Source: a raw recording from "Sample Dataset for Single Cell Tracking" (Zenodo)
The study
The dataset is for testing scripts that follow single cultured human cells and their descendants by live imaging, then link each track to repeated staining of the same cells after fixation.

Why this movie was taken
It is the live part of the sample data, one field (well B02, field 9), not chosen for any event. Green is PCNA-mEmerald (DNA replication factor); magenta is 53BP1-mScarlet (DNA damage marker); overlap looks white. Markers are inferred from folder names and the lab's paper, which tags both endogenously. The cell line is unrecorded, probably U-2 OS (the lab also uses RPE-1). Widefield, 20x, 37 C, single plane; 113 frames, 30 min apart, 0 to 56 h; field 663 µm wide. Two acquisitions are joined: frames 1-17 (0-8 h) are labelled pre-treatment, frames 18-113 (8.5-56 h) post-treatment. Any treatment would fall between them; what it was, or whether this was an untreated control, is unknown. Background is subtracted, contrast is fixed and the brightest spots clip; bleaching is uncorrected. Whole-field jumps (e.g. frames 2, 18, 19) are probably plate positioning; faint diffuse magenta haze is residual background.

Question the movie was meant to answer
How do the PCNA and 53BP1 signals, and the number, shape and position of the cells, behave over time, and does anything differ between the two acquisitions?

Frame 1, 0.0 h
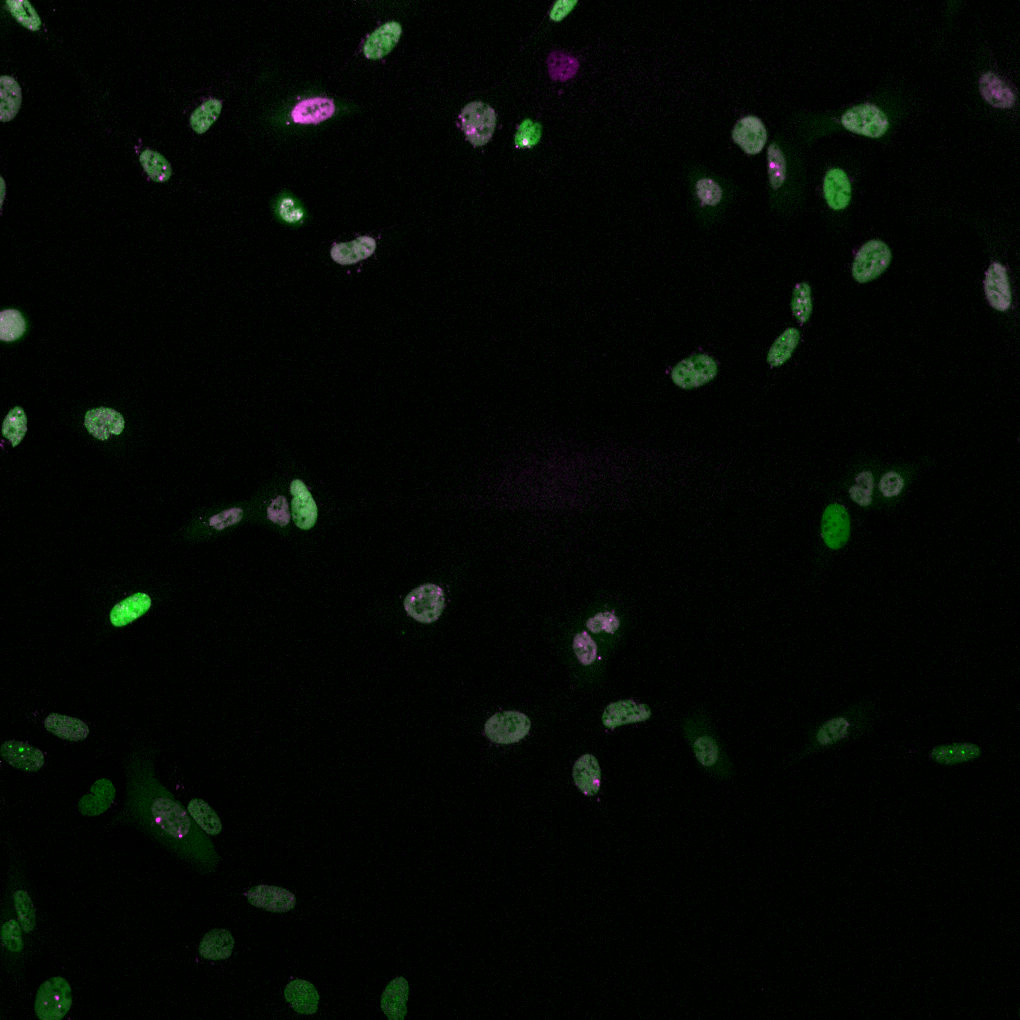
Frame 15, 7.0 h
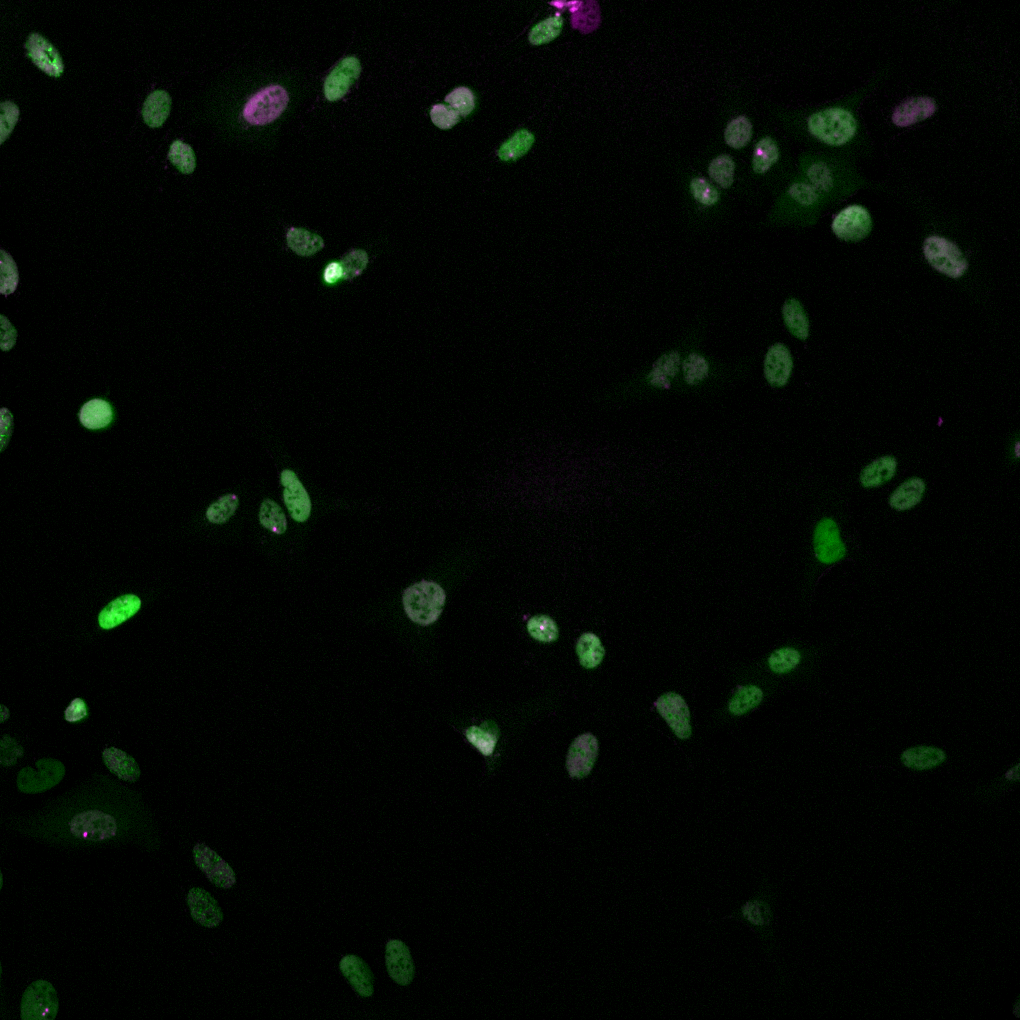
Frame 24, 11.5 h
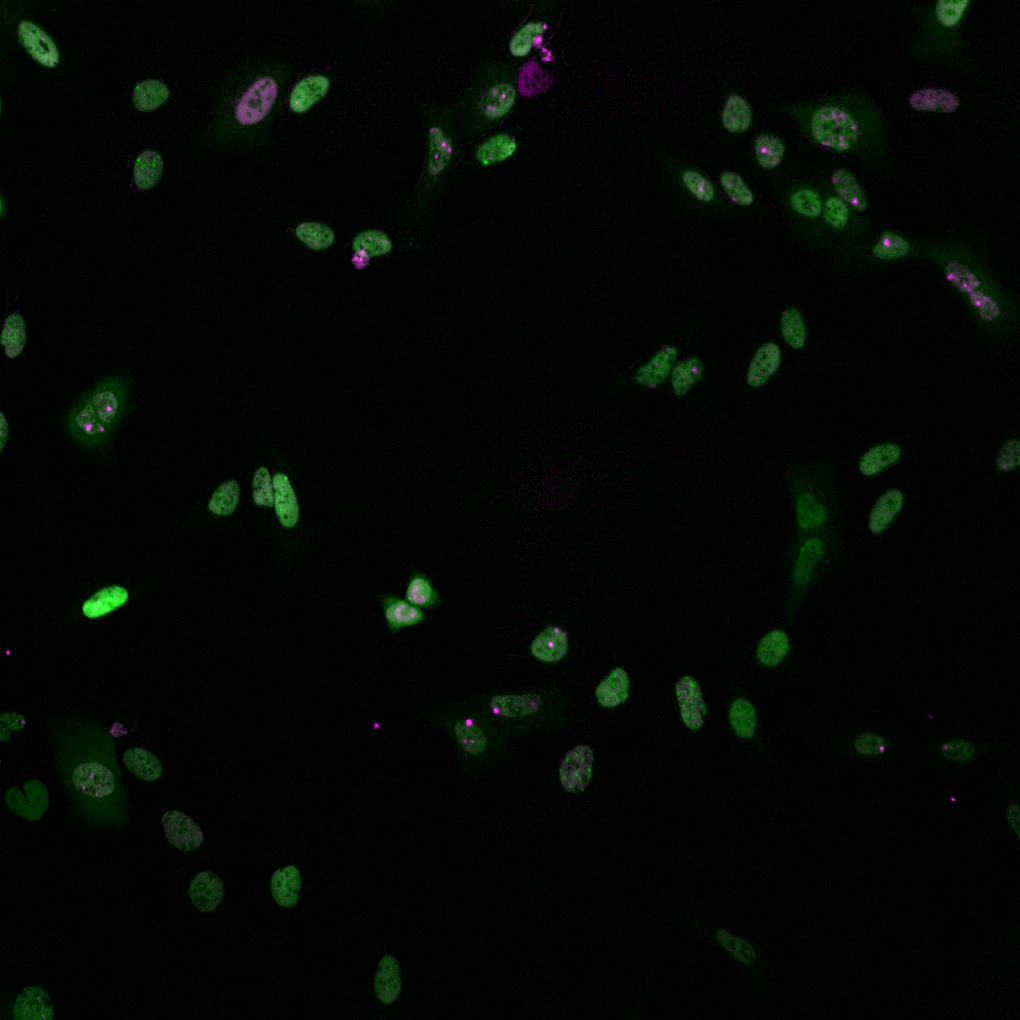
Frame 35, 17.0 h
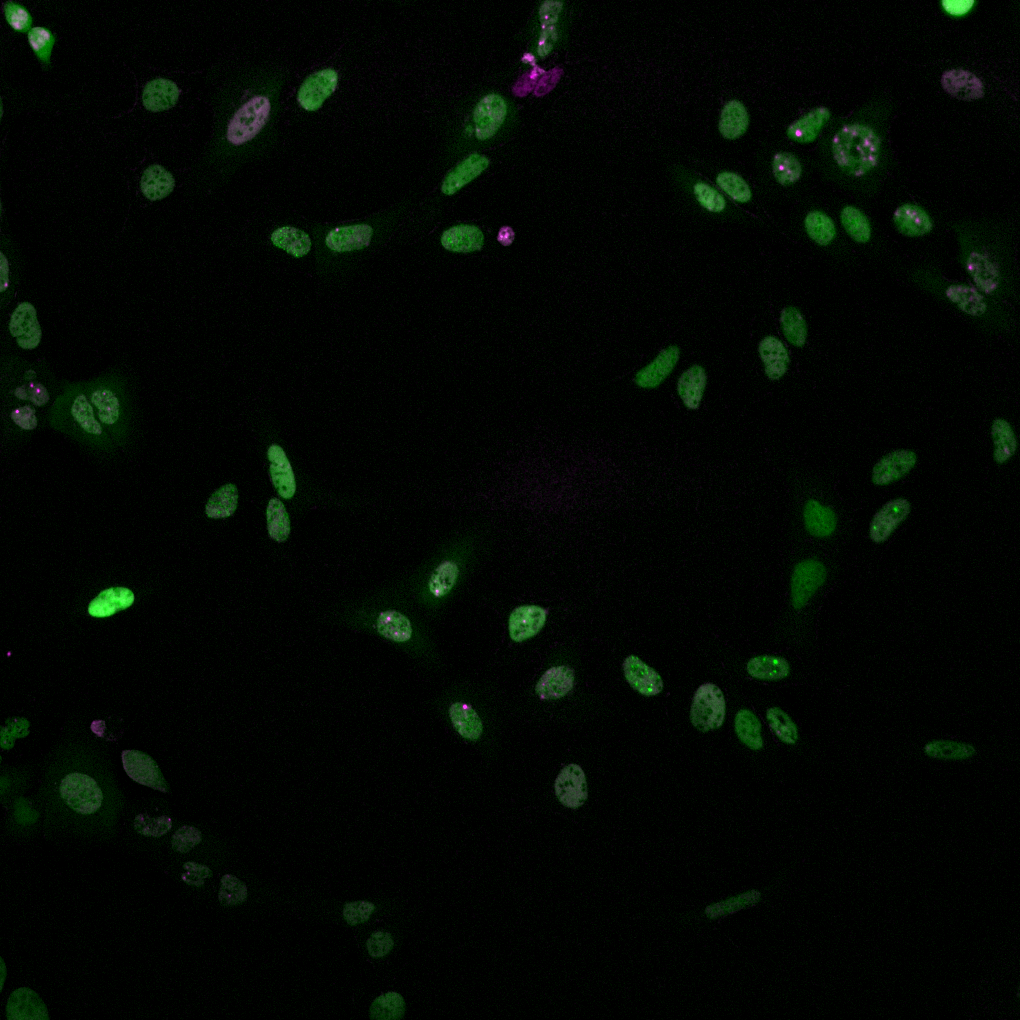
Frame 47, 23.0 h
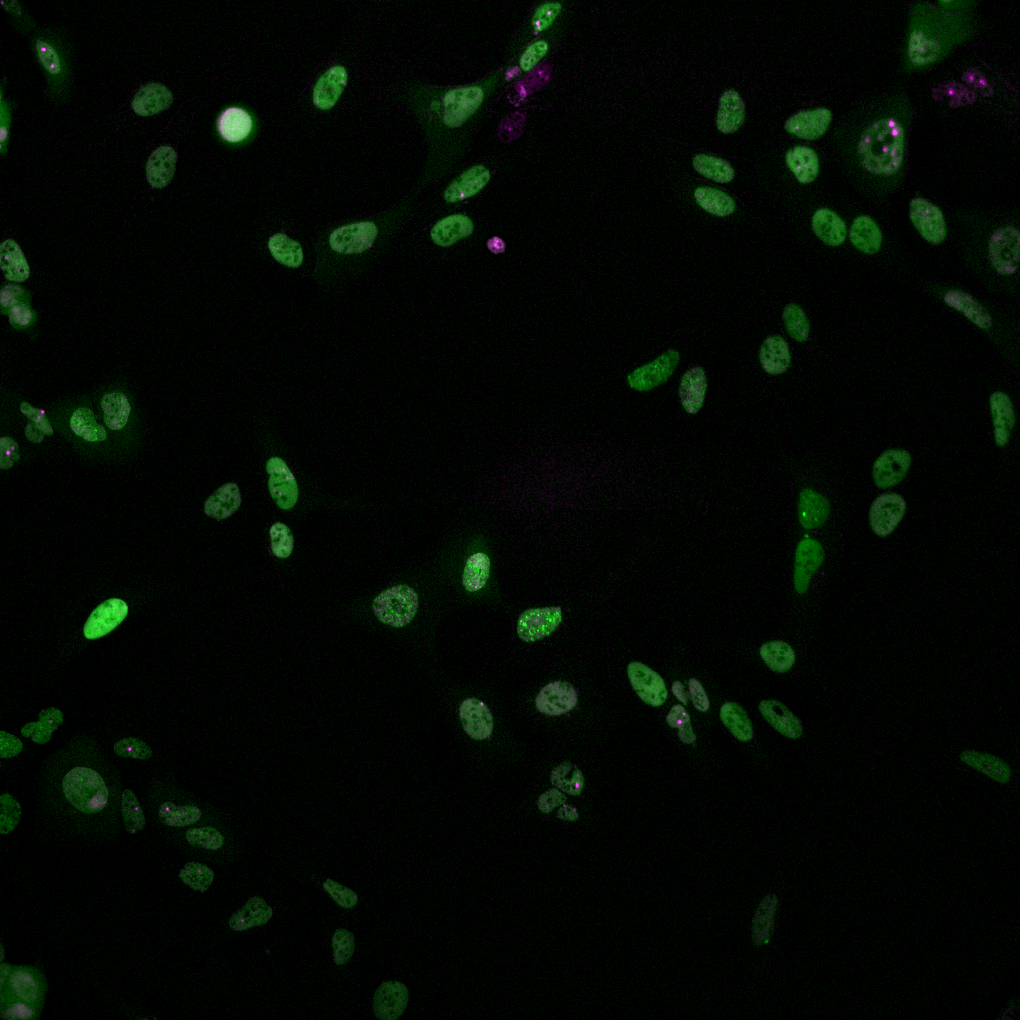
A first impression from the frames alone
Two cells with unusually long focus-free interphase both stall as round cells and die. Seen: the upper-left nucleus shows no clear PCNA foci for about 22 h, rounds by 22.5 h and fragments at about 36 h. The left bright nucleus shows none for about 30 h, rounds by 31 h, frays from 37 h and is lost by 41.5 h. Most other cells divide within 1-2 h of rounding. Inference: both may have waited in G2 with unresolved damage or excess DNA content, then entered a mitosis they could not complete. Two other long-waiting upper-left nuclei did divide, so long G2 would be a risk factor rather than a certainty. DNA content was not measured.

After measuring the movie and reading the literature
Two cells stall in division and die
In one field of human cells, two cells finished copying their DNA, waited about 12 and 27 hours, rounded up to divide, stayed round for about 13.5 and 6.5 hours and died, but six of the eight cells that waited at least 12 hours did not die, so waiting alone does not explain it.

First, what failed or could not be tested. Across 49 timed mitoses in this single field, G2 and mitotic length are not significantly correlated (Spearman 0.25, p = 0.08). The link between waiting and death is significant only at cutoffs of 10-12 h, not at 8, 14, 18 or 24 h. There is no second movie, DNA dye, cyclin or spindle marker, so cause is untested.

What is seen is clear: two of 49 cells try to divide, stall and die. Cell A loses its nuclear outline at 22 h, is a sphere until 35.5 h and bursts into blebs at 36 h. Cell B rounds at 30.5 h, holds until 36.5 h and then blebs and shrinks. All 47 others finished the round stage within three frames; two untimed cells took about 2-3 h and divided.

The first reader's staging is wrong in both cells. In A, PCNA parts from the texture it shares with 53BP1 and forms weak spots near frames 16-20. In B, a few rim spots typical of late S last to about frame 7. They then waited about 12 h and 27 h. That supports G2 and counts against quiescence, but roughly halves A's wait.

Of eight cells that waited 12 h or more, two died and six did not; none of 41 shorter waiters died (Fisher p = 0.024, post hoc). The longest waiter, an upper-left nucleus, spent about 30.5 h focus-free and divided within about an hour. Others did so after 24 h and 19 h. Long G2 is at most a weak risk factor.

Size is no better. A and B rank fourth and first of 52 mitotic spheres, but B is clipped and thereby inflated, brighter cells measure larger, and several cells about as large divided. PCNA gain during G2 does not separate them either: divider 65 gained more than A. 53BP1 is mixed: high but mostly diffuse and falling in A, flat in B.

Could processing have produced this? The stalls and blebbing are visible in single frames, in both channels for A, so contrast, jumps and the join at frame 17-18 cannot create them. Clipping and 30-min sampling limit weak foci, size and durations. The raw 16-bit data were not available.

The nearest opened paper, PMC11735404, shows arrest and death in mitosis after S/G2 damage in human cells; PMC13726689 shows the waiting rule in yeast. Only two timed individual cells remain as new. I rate this an ordinary event, correctly noticed, with over-long focus-free times and a weakly supported cause.

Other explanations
1. Rounding from G1/quiescence or plain detachment. Against: S-phase spots seen in both (2 of 2), nuclear outline lost, hours as a smooth sphere. Likelihood 0.05.
2. Unresolved damage held them in G2 and stopped mitosis. For: A is near the top of the field for 53BP1, and its 53BP1 spot score rises in G2 (about 0.30 to 0.4-0.56, frames 32-43); B's 53BP1 rank rises from the field median to about the 90th percentile. Against: A's signal is mostly diffuse and falls in absolute level (151 to about 55); B's absolute level is flat and its spot score falls (up to 0.78 to 0.34-0.37), so its rank rises because the field dims. No damage test possible. Likelihood 0.3.
3. Tetraploidy or overgrowth. For: green sphere size ranks A 4th and B 1st of 52 (chance 0.002, post hoc); in the red channel A ranks 2nd of 37. Against: B's sphere clips at 255, which inflates its size, and it could not be measured in red; size rises with brightness generally (Spearman 0.39, p=0.004); events 28, 10, 79 and 12 are about as large and divided; size does not track mitotic time among the others (0.04). PCNA gain in G2 does not separate them: A 22%, B 39%, against 32% in divider 65 and 10% in divider 25. Likelihood 0.35.
4. Coincidence of two rare mitotic failures. n=2, post hoc choice, left-censored tracks. Likelihood 0.45.
5. Light damage or treatment at 8-8.5 h: unknown treatment, most cells divide; not excludable.
Likelihoods overlap; rivals 2-4 are not exclusive.

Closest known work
Nearest, opened: PMC11735404. Irradiated human cells: those hit in S/G2 arrest in the first mitosis and die; mitotic death correlates with arrest and needs the spindle checkpoint. Same: arrest then death after S/G2. Differs: heavy known damage; passages read do not relate G2 length to outcome. Left as new: only two individual cells with S exit timed by PCNA, under an unknown condition.
PMC13726689 (opened): budding yeast; longer damage-induced G2/M arrests raise aberrant, lethal mitoses through securin. Same: the proposed rule, with large counts. Differs: yeast, induced damage.
PMC12176655 (opened): same reporters, extended G2 under replication stress; no mitotic death in passages read.
PMC12316910 (abstract only): human G2 damage mostly gives mitotic bypass and tetraploid G1; A and B instead entered mitosis.
PMC6120658 (abstract only): Mcl-1 loss as a death timer in mitotic arrest.
PMC5464964 (abstract only): endogenous PCNA as a cell-cycle reporter.

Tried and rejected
- My earlier claim that PCNA gain during G2 separates A and B from long-waiting dividers: withdrawn. Divider 65 gained 32%, more than A's 22%.
- B as the largest mitotic cell: weakened, because its sphere clips.
- A and B first tracked from wrong coordinates; redone.
- The automatic S-exit rule missed A's and B's foci; set by hand from texture correlation, spots and close-ups. Events 25 and 65 were also added by hand. Removing both dividers lowers the 12 h table to p=0.014 (2 of 6), so including them is the conservative choice.
- Event 12 showed no S foci for at least 22 frames and divided; left-censored and omitted. Counted as a long waiter, p becomes 0.029. Events 7, 9, 14 and 15 are also censored and omitted; event 35 could not be timed.
- Backward track of event 65 jumped to event 37; redone forwards. Events 71/72 share a track; one used.
- Round-stage times are detection counts at 30 min with hand corrections, error about one frame.
- Dead bodies leaving magenta remnants beside neighbours fit engulfment with acid loss of green; not tested.
- Searches for human G2-length, overgrowth and tetraploid links found no paper on this exact correlation; a limited search.

